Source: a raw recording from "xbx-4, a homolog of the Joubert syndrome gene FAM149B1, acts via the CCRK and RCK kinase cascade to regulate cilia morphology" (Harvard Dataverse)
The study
XBX-4 is the worm homolog of FAM149B1, a Joubert syndrome protein. The authors filmed GFP-tagged XBX-4 in sensory cilia of live wild-type worms and of mutants lacking normal DYF-18 (the worm CCRK kinase), made kymographs and measured particle velocities.

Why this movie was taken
It is one of several wild-type recordings of the AWA olfactory neuron, whose cilia are in the head; dyf-18 mutants were filmed in the same way. The deposit includes recordings used for kymographs and others filed as not moving or discarded; which this is, is not stated. Grey is XBX-4::GFP, expressed from a gpa-4-derived AWA promoter (inferred from the file name). Dendrites and tissue autofluorescence may also appear; nothing is labelled. Single plane, one channel (488 nm), 512 x 512 px, 0.133 µm per pixel (field about 68 µm), 236 frames about 0.301 s apart, 0 to 70.7 s. No stimulus is recorded; age, immobilisation and orientation are unknown. Lightly smoothed, fixed contrast, gamma 0.5; bright spots may clip. No bleach correction. The stack was probably motion-aligned: shifting black borders and whole-image jumps or rotations can be artefacts.

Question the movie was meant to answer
How is XBX-4::GFP distributed in wild-type AWA cilia, and does any of it move along them over about 70 s?

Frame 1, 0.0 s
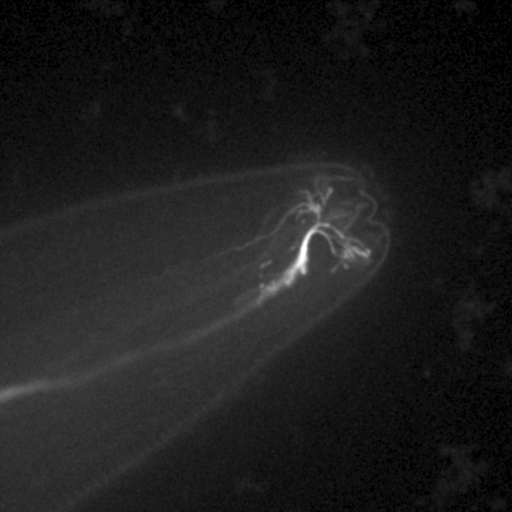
The AWA olfactory neuron detects volatile odours such as diacetyl. Its dendrite runs forward to the nose and ends in a cilium that, in earlier work, splits into many fine branches whose ends are embedded in the amphid sheath glia (PMC11593760). Cilia depend on intraflagellar transport (IFT): kinesin-2 motors carry cargo outward along microtubules and dynein returns it. In other studies, CCRK-family kinases such as DYF-18 limit ciliary length and regulate IFT, and FAM149B1 is linked to CCRK. The experiment asks where XBX-4::GFP sits and whether it travels like IFT cargo.

Here XBX-4 is already distributed through the neuron's sensory ending. The dendrite looks weak and blurred, probably because much of it lies out of focus, and leads to a ragged zone and then a thick, very bright trunk, probably the ciliary base and proximal cilium, though no marker defines that boundary. The trunk's brightest part is clipped, so its enrichment cannot be measured. Beyond it, XBX-4 extends into slender curved branches reaching toward the nose tip, so it is not confined to the base. A dimmer arbor, with a thin process trailing backward, meets the crest of these branches through a short stalk. It is therefore probably part of the same cilium, although an overlapping ending of the partner AWA cannot be excluded in one plane. Uneven signal along the branches could be cargo or overlapping filaments; one frame cannot show whether any of it moves.

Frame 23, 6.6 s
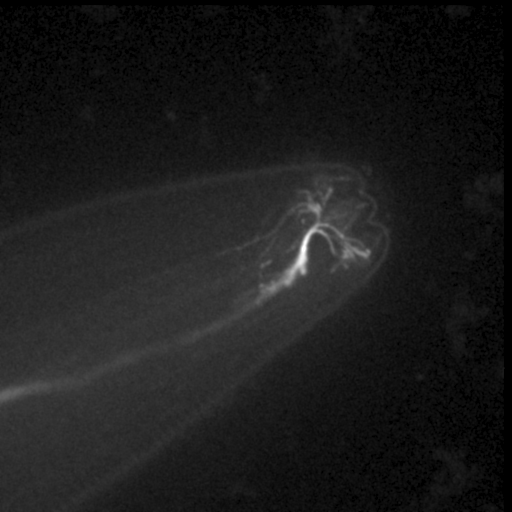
XBX-4 keeps essentially the same distribution over these 6.6 s: dense in the trunk and ragged zone, weaker in the dendrite and present out to the branch tips. No branch visibly grows, retracts or empties, so the ciliary arbor is effectively fixed on this timescale.

The steady pattern hides some traffic. Where the trunk narrows toward its fork, faint brightenings shift outward at roughly 0.5 µm/s, at the slow end of the 0.5 to 1.3 µm/s reported for IFT in other worm cilia. So at least a small part of XBX-4 probably moves like IFT cargo, superimposed on a much larger pool that does not visibly move. No returning movement stands out, and the thin branches show no directed movement yet. A small spot inside the dimmer arbor becomes clearer, and the thin process trailing backward can be traced slightly farther, but neither shows a directed path; a slight focus change could explain both.

The head slid about 1 µm forward relative to the outside debris, which alignment removed, so this is animal motion, not transport.

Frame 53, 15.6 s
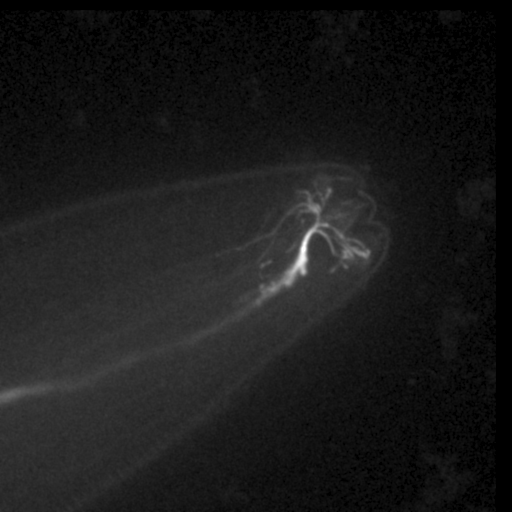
XBX-4 moves outward through the narrowing part of the trunk, toward the fork where the branches begin. Faint packets advance there at about 0.7 µm/s, a typical worm IFT speed, while none can be seen returning. In other work, an IFT particle protein in AWA was likewise seen moving in the primary stalk and only very rarely in the thin branches (PMC11593760).

The visible total stays nearly fixed: the dense trunk, the individual branches and the tip cluster nearest the nose keep their shape for another 9 s, and no branch fills or empties. Most XBX-4 may therefore be held in place, perhaps on the axoneme or membrane, or outward delivery may be matched by a return too dim to see.

The small spot inside the dimmer arbor stays put, unlike cargo, and then becomes fainter. The thin backward-trailing process sharpens at about the same time. Near 13.4 s the trunk and the dendrite brighten together within one or two frames, too abrupt for transport, so a small focus shift is the likely cause of such changes. The head again slides about 1 µm forward relative to the debris.

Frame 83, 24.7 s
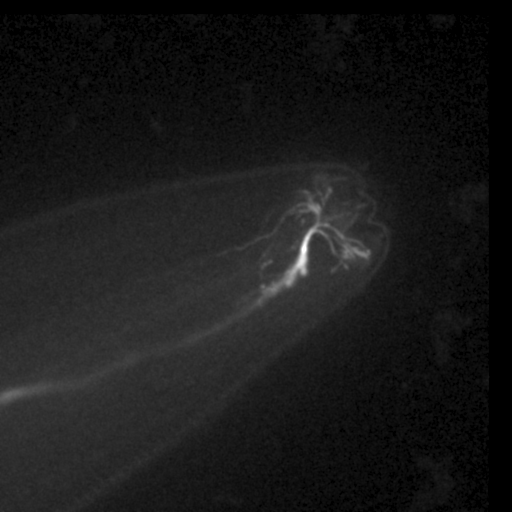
XBX-4 packets keep travelling outward through the narrowing trunk, now clearly enough to follow singly. About three cross it in 9 s at roughly 0.75 to 0.85 µm/s. The brightest enters at the start of the interval and reaches the fork near the arch's crest about 3 s later. These speeds and the single direction fit anterograde IFT, although nothing here identifies the motor, and no return movement stands out.

The bulk of XBX-4 still fills the same arbor: the curved branches and the tip cluster keep their layout, and no lasting build-up appears at the tips or loss at the base. The packets add only a few percent to the trunk's steady signal, so most of the pool is either retained or exchanging invisibly.

The small spot inside the dimmer arbor is clearer again in the same place, so its earlier fading was probably a focus or signal-level effect. It is better read as a fixed accumulation or a filament seen end-on. The backward-trailing process is sharper, while faint strands beside it are less distinct, as expected if the head tilts slightly through the focal plane. The head slides about another 1 µm forward.

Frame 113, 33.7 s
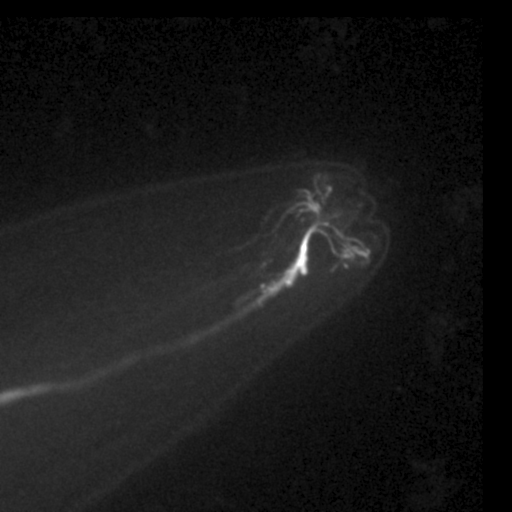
The AWA ending shifts in depth, bringing a different set of branches into focus, while XBX-4's overall layout hardly changes. The main step comes near 30.7 s: within a few frames the trunk brightens by about a third, the dendrite sharpens along its whole visible length, and the arch and the short stalk to the dimmer arbor dim. In the dimmer arbor, a hazy patch near the head margin resolves into a loop, probably one curling branch or two crossing ones. The long backward-trailing process fades as strands beside it sharpen, and faint filaments appear alongside the dendrite next to the ragged zone. Changes this abrupt and widespread, with no signal front between them, fit a small head movement in depth, not branch growth or XBX-4 redistribution.

Outward XBX-4 traffic in the narrowing trunk can still be made out before and after the step, with packets near 25 s and 33.6 s moving at about 0.5 to 0.8 µm/s. The step itself must not be read as a wave of cargo. The loop and neighbouring strands show that XBX-4 occupies more of the finely divided arbor than the first frame revealed. The head slides forward nearly another 1 µm.

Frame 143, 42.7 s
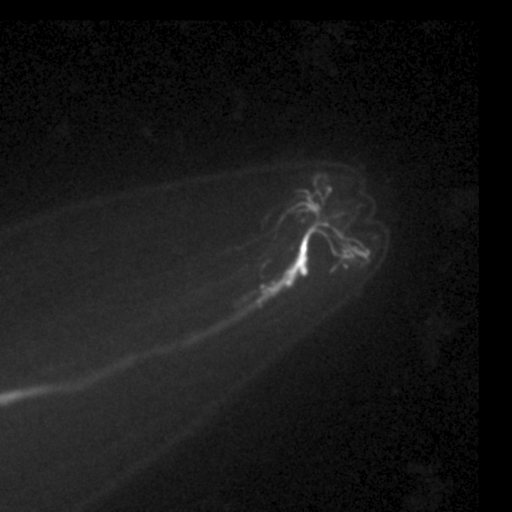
XBX-4 keeps flowing outward along the narrowing trunk, and this calmer interval gives the clearest view of it so far. Several packets cross toward the fork at about 0.65 to 0.95 µm/s, a few seconds apart, with no comparable inward movement. A return leg may be absent from view because it carries dimmer or more scattered XBX-4. Beyond the fork the thin branches show no directed movement, so packets may disperse or become too dim where the cilium divides.

The static pool keeps its arrangement while more fine branching comes into focus. The curl near the head margin sharpens into a nearly closed loop, favouring one bent branch over two crossing ones. Beside the ragged zone, what looked like a speck becomes part of a thin hooked filament, and faint strands extend from the arbor's junction toward the nose. These gains are gradual and local, so slow depth drift is their likeliest cause.

Some apparent XBX-4 puncta are thus probably filaments partly in focus, not cargo. The bright knob ending the short branch beside the loop holds its position throughout, consistent with a local accumulation or a branch turning through the focal plane. The head's forward slide slows to roughly 0.6 µm.

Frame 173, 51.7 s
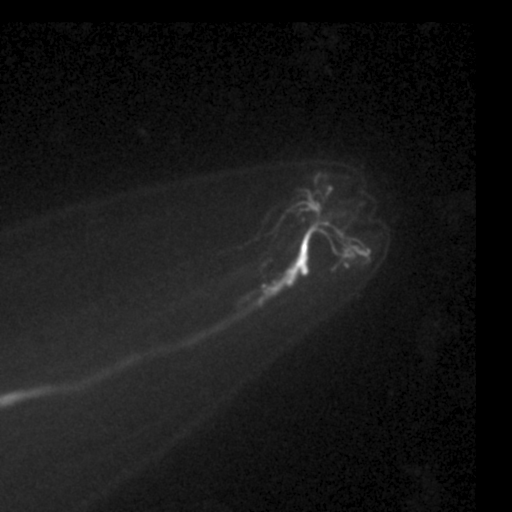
XBX-4 keeps its place throughout the ciliary arbor while outward traffic in the narrowing trunk continues more faintly. One packet crosses near 44 s at about 0.7 µm/s, and another starts toward the fork near 50 s. Packets may leave the base irregularly, or the slow loss of GFP signal may make weak ones harder to see.

The other changes look like branches moving in and out of focus. The long backward-trailing process stays dimmer than in the first half-minute but can still be traced along the same path, so it is a standing structure and is neither growing nor filling. The far side of the loop near the head margin weakens, leaving an open hook, and the hooked filament beside the ragged zone dims. A small depth change explains these better than XBX-4 moving between them.

The knob beside the loop and the isolated spot below the nose-side cluster both stay put for the whole 9 s, so neither behaves like travelling IFT cargo. Both could be retained XBX-4 or branch ends. The thin branches still show no directed movement. The head slides forward another half micrometre or so.

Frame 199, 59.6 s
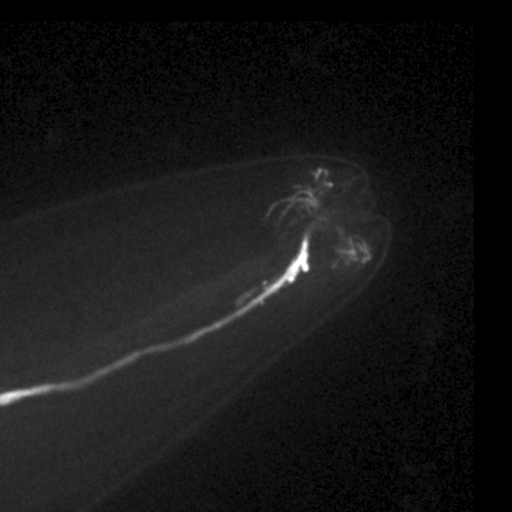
The AWA ending is now seen at a different depth, and XBX-4 proves abundant in the dendrite as well as the cilium. For almost 7 s the layout changes little, and outward traffic continues in the narrowing trunk: packets cross near 52 s and 54.5 s at about 0.75 to 1 µm/s. Then, between 58.4 and 59.6 s, the dendrite turns from a faint haze into a sharp, bright line. It brightens along roughly 37 µm at once, which would need flow near 30 µm/s, far beyond known IFT speeds. Meanwhile the arch linking the trunk to the nose-side cluster nearly disappears, though the cluster beyond it remains. A focus change or a small head movement in depth explains both; an influx of XBX-4 does not.

The dendrite's weak signal until now, and the steep rise at its end, were therefore partly defocus. XBX-4 still looks densest at the knobbed dendrite–cilium junction, although clipping limits comparison. The loop near the head margin now resolves into short, bright-tipped branches, while the backward-trailing process is lost. Brightness across this jump cannot measure transport, and packets cannot be followed through it.

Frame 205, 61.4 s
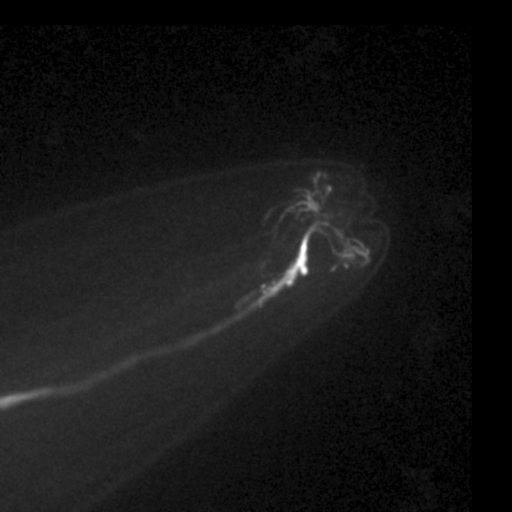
The AWA ending moves back toward its earlier depth, and XBX-4 reappears along the arch while the dendrite fades. The dendrite brightens slightly further to a peak near 60 s, then loses most of that gain along its whole visible length in about a second, with the steepest drop between 60.5 and 60.8 s. Over the same second the arch between trunk and nose-side cluster returns as at least two fine strands. No signal front runs from dendrite to cilium, so this is not XBX-4 leaving one compartment for the other. Reversal within about 2 s supports the earlier reading of head movement or a focus change; a small muscle twitch is possible, but the frames cannot identify the cause.

The restored arch shows that the trunk and nose-side cluster belong to one continuous ciliary arbor carrying XBX-4. The short branches near the head margin curl together again, and filaments beside the ragged zone become clearer. The outward packets seen earlier in the trunk cannot be followed here, because the depth change swamps their few-percent signal; this gap says nothing about whether transport continued.

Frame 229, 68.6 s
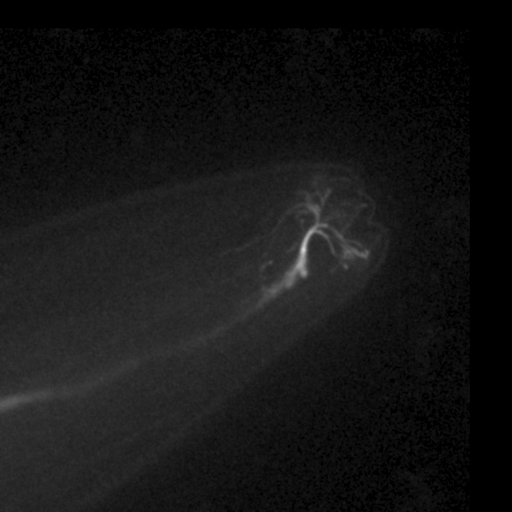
The AWA ending settles back to roughly the depth of the opening seconds, showing again how its XBX-4-bearing branches join. The short stalk between the arch's crest and the dimmer arbor, blurred since about 30 s, sharpens by about 65 s and then holds its place. Its return along the same line supports reading that arbor as branches of this same cilium, although overlap with the partner AWA remains possible without a depth series.

The backward-trailing process, about 14 µm long, returns along its old path within a few seconds, as does the hooked filament beside the ragged zone. Meanwhile the dendrite and ragged zone blur, and the arch resolves into two smooth strands. This exchange fits continued depth change, not XBX-4 passing from base to branches. The trunk loses far more brightness than the nose-side cluster, so its dimming over these seconds is mostly defocus, though bleaching contributes.

Outward movement in the narrowing trunk is uncertain now. One streak near 68 s has the right direction and speed, but inward-looking streaks are almost as strong while the focus recovers. XBX-4 remains broadly distributed, and this stretch neither confirms nor contradicts the earlier traffic.

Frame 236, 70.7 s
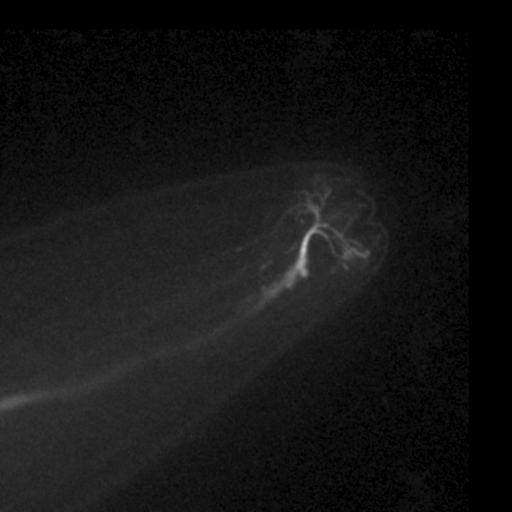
XBX-4 holds its distribution through these last 2 s: the trunk, stalk, two-stranded arch and nose-side cluster keep their positions, and no branch fills or empties. At typical worm IFT speeds, a particle would cover only about 1 to 2.7 µm in this time. I can follow none, but the signal has fallen and the interval is too short to separate faint packets from noise.

The backward-trailing process fades unevenly, leaving a short brighter stretch partway along it, and the hooked filament beside the ragged zone weakens. The brighter stretch lies where the process has been slightly brighter since the start, so it is a fixed feature, perhaps a local XBX-4 accumulation or a bend, and not newly arrived cargo.

Over 70 s, this wild-type AWA shows XBX-4 in the dendrite, near the ciliary base and throughout the branches. Most of it looks stationary or in balanced exchange, but a small fraction moved outward through the narrowing trunk at about 0.7 µm/s until the head shifted near 59 s. No return movement and no traffic in the thin branches were detected. Outward packets at that speed fit anterograde IFT; an IFT mutant would be needed to show that IFT carries them.

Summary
AWA senses volatile odours through a dendrite ending in a branched cilium at the nose. XBX-4::GFP marks the dendrite, a ragged zone near the probable ciliary base, a very bright trunk and fine branches reaching the nose-side cluster. This layout is present at 0.0 s and persists to 70.7 s, with no branch clearly growing, retracting, filling or emptying. Over that steady pool, faint XBX-4 packets move outward where the trunk narrows toward its fork, at about 0.7 µm/s, from the opening seconds until the head shifts near 59 s.

Most other changes come from the head moving through focus. A small step near 30.7 s brightens the trunk and sharpens different branches. Between 58.4 and 59.6 s, the whole visible dendrite sharpens as the arch linking trunk to cluster nearly vanishes; by 61.4 s this has largely reversed. The stalk joining the dimmer arbor to the arch, visible at 0.0 s and clear again from about 65 s, suggests one branched cilium, though overlap with the partner AWA remains possible. Ciliary signal falls by about half overall, alongside the tissue background, so bleaching contributes as well as defocus.

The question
The movie largely answers the question. It shows distribution well: XBX-4 occupies the dendrite, probable ciliary base, trunk and distal branches, best seen by combining 0.0, 42.7, 61.4 and 70.7 s. Clipping, gamma and depth changes prevent reliable ranking of these compartments, and no marker defines the base.

Some XBX-4 moves. About 16 outward packets can be counted in 44 s of steady focus, with a median near 0.75 µm/s (most 0.5 to 1 µm/s), each only a few percent above the steady signal. The clearest lie between 15 and 43 s. Inward movement is not above noise. The thin branches show none, although a regular series of packets a quarter as bright would probably have been detected. After 59 s the focus changes make movement untestable. Direction and speed fit anterograde IFT, but the motor is not shown. This movie alone cannot reveal any effect of DYF-18; one dyf-18 recording filmed the same way also shows XBX-4 tracks, so transport is not abolished in that animal.

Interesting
1. Outward XBX-4 packets become undetectable at or just past the fork. They may split among branches, dim, or unload there. In AWA, the IFT protein OSM-6 also moves in the primary stalk and only very rarely in thin branches (PMC11593760). The movement is well supported, its fate uncertain. Two-colour imaging with an IFT protein and an IFT mutant would test whether XBX-4 rides IFT.

2. The trunk's base bears side knobs, and a hairpin-like filament lies beside the nearby dendrite (61.4 s). These may be short branches or periciliary membrane folds where XBX-4 collects. The shapes are moderately certain, the interpretation is speculative. Axonemal tubulin, membrane and transition-zone markers could test it. A thin process about 14 µm long, trailing backward from the dimmer arbor (24.7 s), needs the same markers: it could be a recurrent ciliary branch or the partner AWA's dendrite.

3. XBX-4's layout stays steady for 70 s although some of it is always moving outward. The bulk could be bound to axoneme or membrane, or a return flow too dim to see could balance delivery. Broad distribution is well supported, the mechanism is unknown. Photobleaching the trunk or single branches, with free GFP as control, would separate these possibilities.

